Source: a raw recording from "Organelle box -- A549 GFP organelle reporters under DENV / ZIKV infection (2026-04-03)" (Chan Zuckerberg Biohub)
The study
Live A549 human lung adenocarcinoma cells, each well carrying one GFP-tagged organelle marker, were imaged in 3D every 6 h on a spinning-disk confocal in two uninfected control wells, a Dengue-virus well and a Zika-virus well. The collection allows organelles and cell shape to be compared across these conditions; no particular field was chosen for what it shows.

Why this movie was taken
It is one of nine fields from the Zika well (D2) with GFP-tagged NCLN, a marker for endoplasmic reticulum. Left: GFP, the archive's maximum projection, which may miss part of the cells' depth; gamma 0.7, and the brightest parts can saturate. Right: label-free phase of the same field, one plane, reconstructed from brightfield. Scale 0.352 µm per pixel. There are four frames, at 0, 6, 12 and 18 h after the first; filming began a few hours after virus was added, and the dose is not given. No channel reports which cells are infected. Cells can move, divide or detach unseen between frames. Bleaching, drift and focus are not corrected. Fields of one well may overlap and are not independent replicates.

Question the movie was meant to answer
Do the NCLN-GFP signal, its distribution, or the shape and number of cells change over 18 h in the Zika well, and does any change differ from the uninfected and Dengue wells?

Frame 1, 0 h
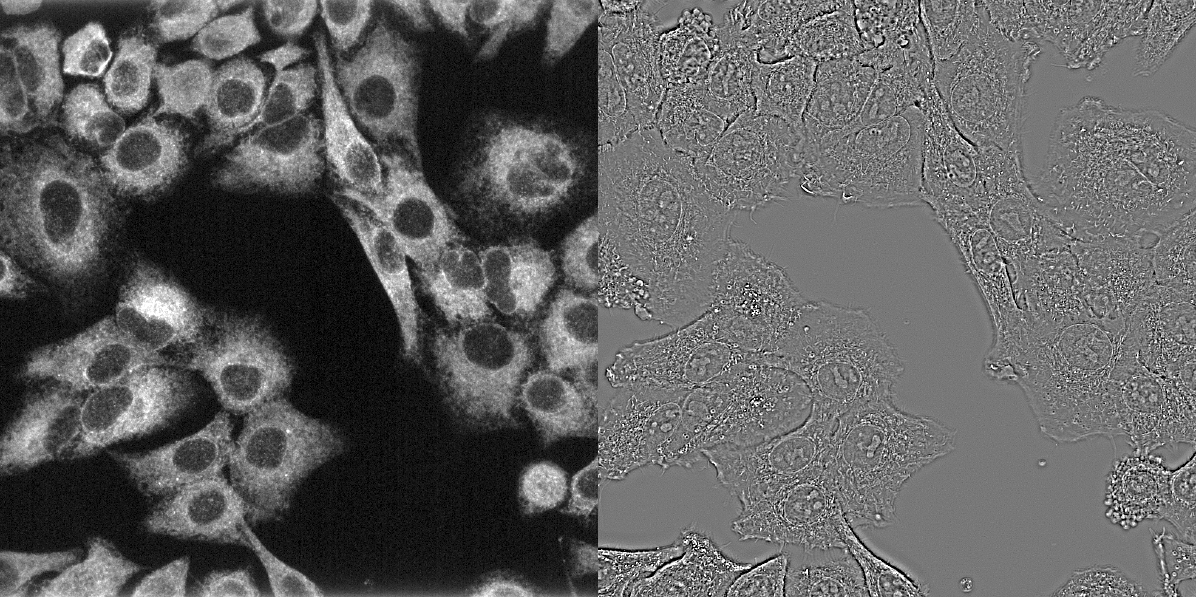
These A549 cells, a lung epithelial tumour line, form spread islands around bare substrate, partly bridged by thin lamellae. Their ER is marked by GFP-tagged NCLN (nicalin), a membrane protein that other work places in a ribosome-bound translocon serving multi-pass membrane proteins (PMC7505659). The ER is continuous with the nuclear envelope, so NCLN outlines dark nuclei, is densest in the thick perinuclear cytoplasm and thins toward the flat margins, where phase shows lamellae extending beyond the detectable signal.

Zika depends on this organelle: its polyprotein is threaded through ER membrane, and its RNA replicates in ER invaginations. In HeLa cells, infected ER gathers into large perinuclear compartments, rising steeply from 16 h after infection (PMC10754076), and in neural progenitors vacuoles and death can follow (PMC7697661). The experiment asks whether such remodelling appears here.

A few hours after virus addition, most cells look healthy, with oval nuclei and evenly graded ER. One cell in the lower-left island already packs bright ER into the hollow of a crescent-shaped nucleus, beside coarse granules in phase. This resembles a Zika replication zone, but uninfected wells also contain cells with one-sided dense ER at this time, so ordinary variation or thick cytoplasm is at least as likely. A few cells elsewhere have lobed or paired nuclei, common in this tumour line. Several compact cells with knobbly surfaces, one of them fully rounded, may be dividing, dying or not yet spread.

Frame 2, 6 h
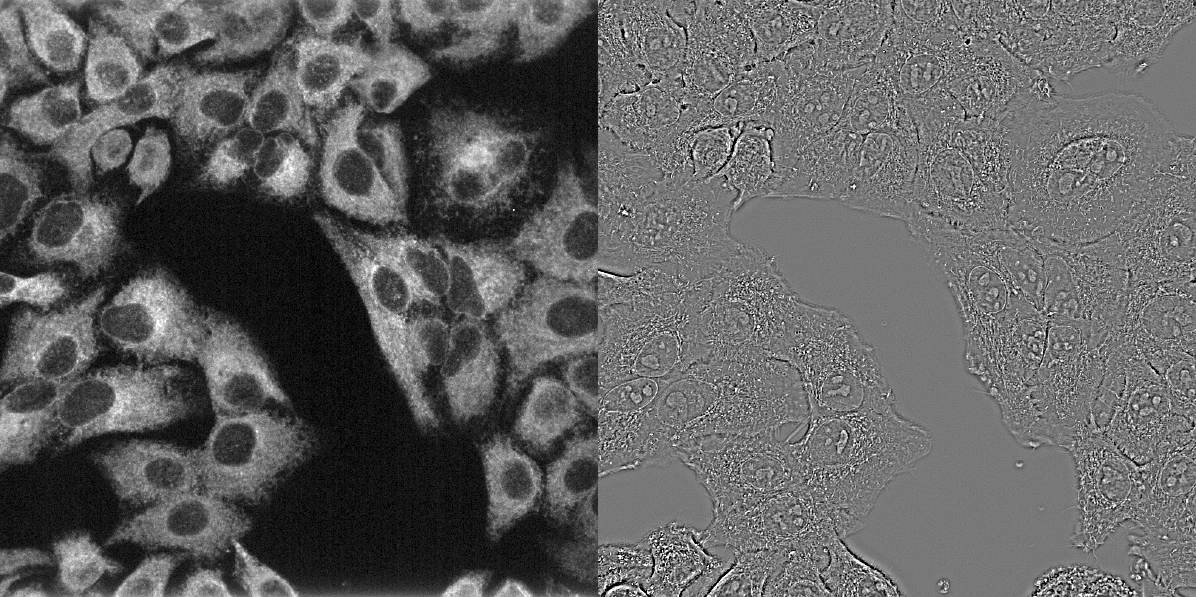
The cells are still growing and spreading, with no field-wide ER collapse or cell loss. Broad lamellae have advanced into the bare substrate, cutting it from about 19% to 15% of the field, and the spindle-shaped cells along the right edge of the central gap have shifted and become part of a broader sheet. Two small, compact neighbours in the upper-left island look like recent daughters. Closely paired nuclei elsewhere may also follow division, although 6 h gaps hide mitosis and migration can produce such pairs.

The clearest ER change is in the very large cell at upper right: NCLN now concentrates between two nuclear lobes in a patch that reaches over twice the field's typical level, while the outer ER looks sparse and reticular. Viral gathering of ER could do this, but so could thick cytoplasm in an already lobed, probably polyploid nucleus.

The earlier candidate in the lower-left island, if tracked correctly, now has an oval nucleus and less concentrated ER, which weakens the replication-zone reading. Where the rounded cell sat, a spread cell with an oval nucleus and similar coarse granules now lies, so that cell probably flattened rather than died, although an unseen division is possible.

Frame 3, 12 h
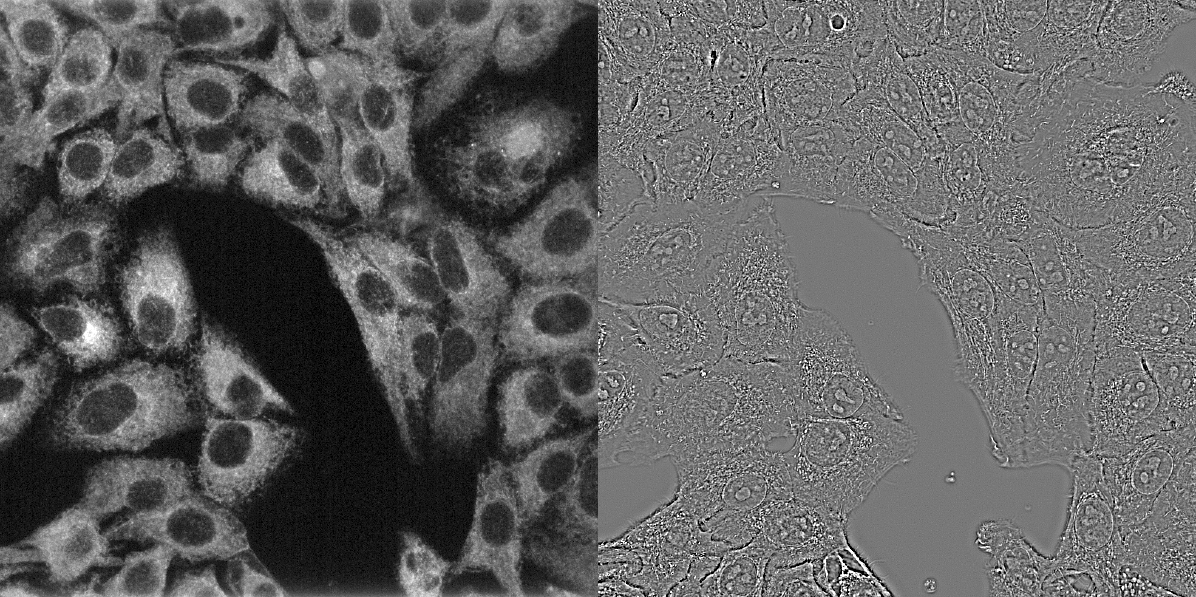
The sheet is still expanding, with bare substrate down to about 11% of the field, and ER gathering stays confined to a few cells. A cell at the edge of the left island has stretched up along the gap to the upper sheet, moving that corner of the gap inward by nearly 20 µm; the islands were already joined behind it, so this widens an existing bridge. Cells along the right edge have stretched along the margin. The two compact cells of the upper-left island appear to have flattened, with larger, clearly outlined nuclei, which fits daughters respreading after mitosis.

In the left island, one cell now packs dense NCLN against an indented nucleus, and its upper neighbour's nucleus has become angular between ER patches. The first could be a left-edge cell that already had bright one-sided ER, or the nearer neighbour whose ER was evenly graded, so a new change cannot be claimed. The large upper-right cell keeps its ER mass, but the patch has become a smooth, rounded body about 12 µm across, lying beside the nuclear lobes. Its compaction fits a maturing flavivirus replication compartment, described as perinuclear ER clusters of 50–300 µm² in HeLa cells (PMC10754076), though an ER whorl or an overlying cell fragment could look alike.

A cell at the top edge has a round NCLN-free hole matching a refractile ring in phase, possibly a vacuole or engulfed debris. Widespread vacuolation and cell loss are not evident.

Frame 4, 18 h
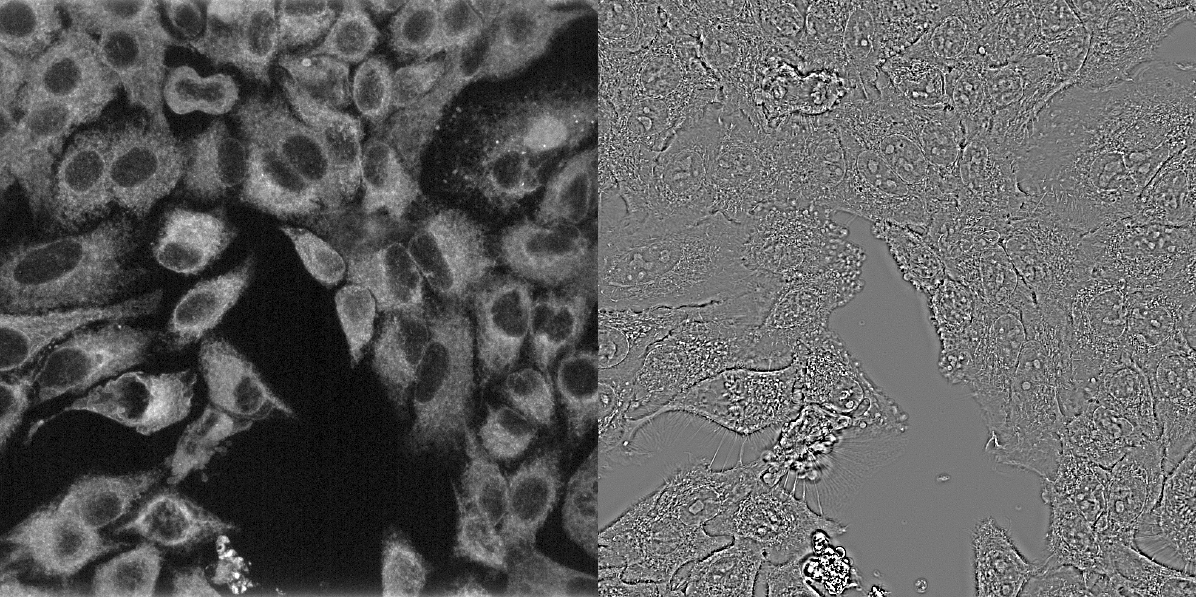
Part of the culture has shifted from spreading to retraction and probably death, while growth continues elsewhere. In the left island, the cell below the wedge-shaped one seems to have shrunk into a ragged, blebbing body. Phase shows it refractile, with fibres radiating over substrate it once covered, so adhesions outlasted the shrinking cytoplasm; contact with the lower-left island is largely broken. A clump of bright NCLN fragments nearby, matching refractile material in phase, is probably a dead cell's remains. This could be Zika cytopathic effect, but infected A549 cells elsewhere die around 48 h at high dose and survive days at low dose (PMC7349056), so background death remains plausible.

A tapered neighbour packs dense ER beside a small dark nucleus and trails a thin tail. It may be the earlier dense-ER cell or the large, evenly graded cell that lay nearest; in the second case retraction alone would have thickened its ER. The giant upper-right cell keeps its smooth, rounded ER body, still about 12 µm across.

In the upper-left sheet, a cell with a waist and ER rimming a dumbbell-shaped clearing is probably in late anaphase or cytokinesis. Two small, dense cells now occupy the right margin of the gap where one long spindle cell lay, and another pair sits on the left margin near a single earlier cell; these look more like fresh daughters than dying cells. Most other cells keep evenly graded ER, so proliferation persists beside local injury.

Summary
A549 cells spread by extending thin lamellae beyond their thick perinuclear cytoplasm, and NCLN-tagged ER follows this geometry: dense around the nucleus and sparse at the margins. Zika is known to use ER membrane for polyprotein insertion and RNA replication, and in HeLa cells gathers it into perinuclear compartments (PMC10754076), so infected cells might reorganise it.

At 0 h most cells had evenly graded ER, with one dense patch beside a crescent-shaped nucleus. By 6 h the sheets had spread, two compact cells resembled recent daughters, and the giant upper-right cell held ER between its nuclear lobes. By 12 h that ER had rounded into a smooth body about 12 µm across, the bridge between the left and upper islands had widened, and one left-island cell packed ER against an indented nucleus.

At 18 h a left-island cell had shrunk and blebbed, leaving retraction fibres, and bright fragments nearby were probably remains of a dead cell. Meanwhile an upper-left cell appeared to be in late anaphase or cytokinesis, and pairs of small cells suggested other recent divisions. Growth and local injury therefore coexisted.

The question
Partly. Within this field, cells spread and crowd throughout, with bare substrate falling from about 19% to 8%, and a few retract and probably die at 18 h. There is no net collapse in cell number, although uncounted cells, movement across the field edges and unseen divisions prevent a growth rate. NCLN stays perinuclear and graded in most cells; dense juxtanuclear ER appears in a few at every time, so no population-wide remodelling is evident.

Compared fields give a limited answer. Spreading is not Zika-specific: bare substrate also falls in two uninfected fields (49 to 34% and 46 to 26%) and a Dengue field (29 to 15%). Typical NCLN brightness falls 10–18% in three Zika fields and 16% in the Dengue field, against +1 and −8% in the uninfected fields, but spreading, bleaching and focus could cause this. Dense one-sided ER occurs in uninfected cells too, and an automated search for bright ER patches did not separate the wells. The sharpest, smoothest juxtanuclear bodies at 18 h were seen only in the Zika and Dengue fields, as were bright NCLN-filled fragments; refractile debris also occurs in an uninfected field. These are suggestive differences from one infected well each, and infection is unmarked, so a Zika effect is not established.

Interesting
1. The giant cell's ER condenses from a patch between nuclear lobes at 6 h into a smooth, rounded body at 12 and 18 h, while its outer ER looks sparse. At roughly 110 µm² it fits the size of replication compartments in HeLa cells (PMC10754076), but an ER whorl, an engulfed fragment or polyploid architecture remain possible. I am confident that it rounds and persists, but not of its cause. Staining for dsRNA, Zika NS3 and centrosomes, plus measurement of DNA content, would separate these.

2. At 18 h two small, dense cells occupy the gap's right margin, where a long spindle-shaped cell with one nucleus lay at 12 h. They are probably its daughters, though two contracted neighbours could look alike. Confidence in division is moderate. Imaging every 10 minutes with a chromatin marker would decide.

3. The shrinking cell at 18 h leaves anchored fibres, suggesting that its body contracted faster than its adhesions released. The retraction is clear and death is probable, but its mechanism is unknown; in other work infected A549 cells usually die later (PMC7349056). Caspase-3/7 and membrane-permeability dyes, a viral reporter and dead-cell counts across all matched fields could distinguish apoptosis, lytic death and background turnover.

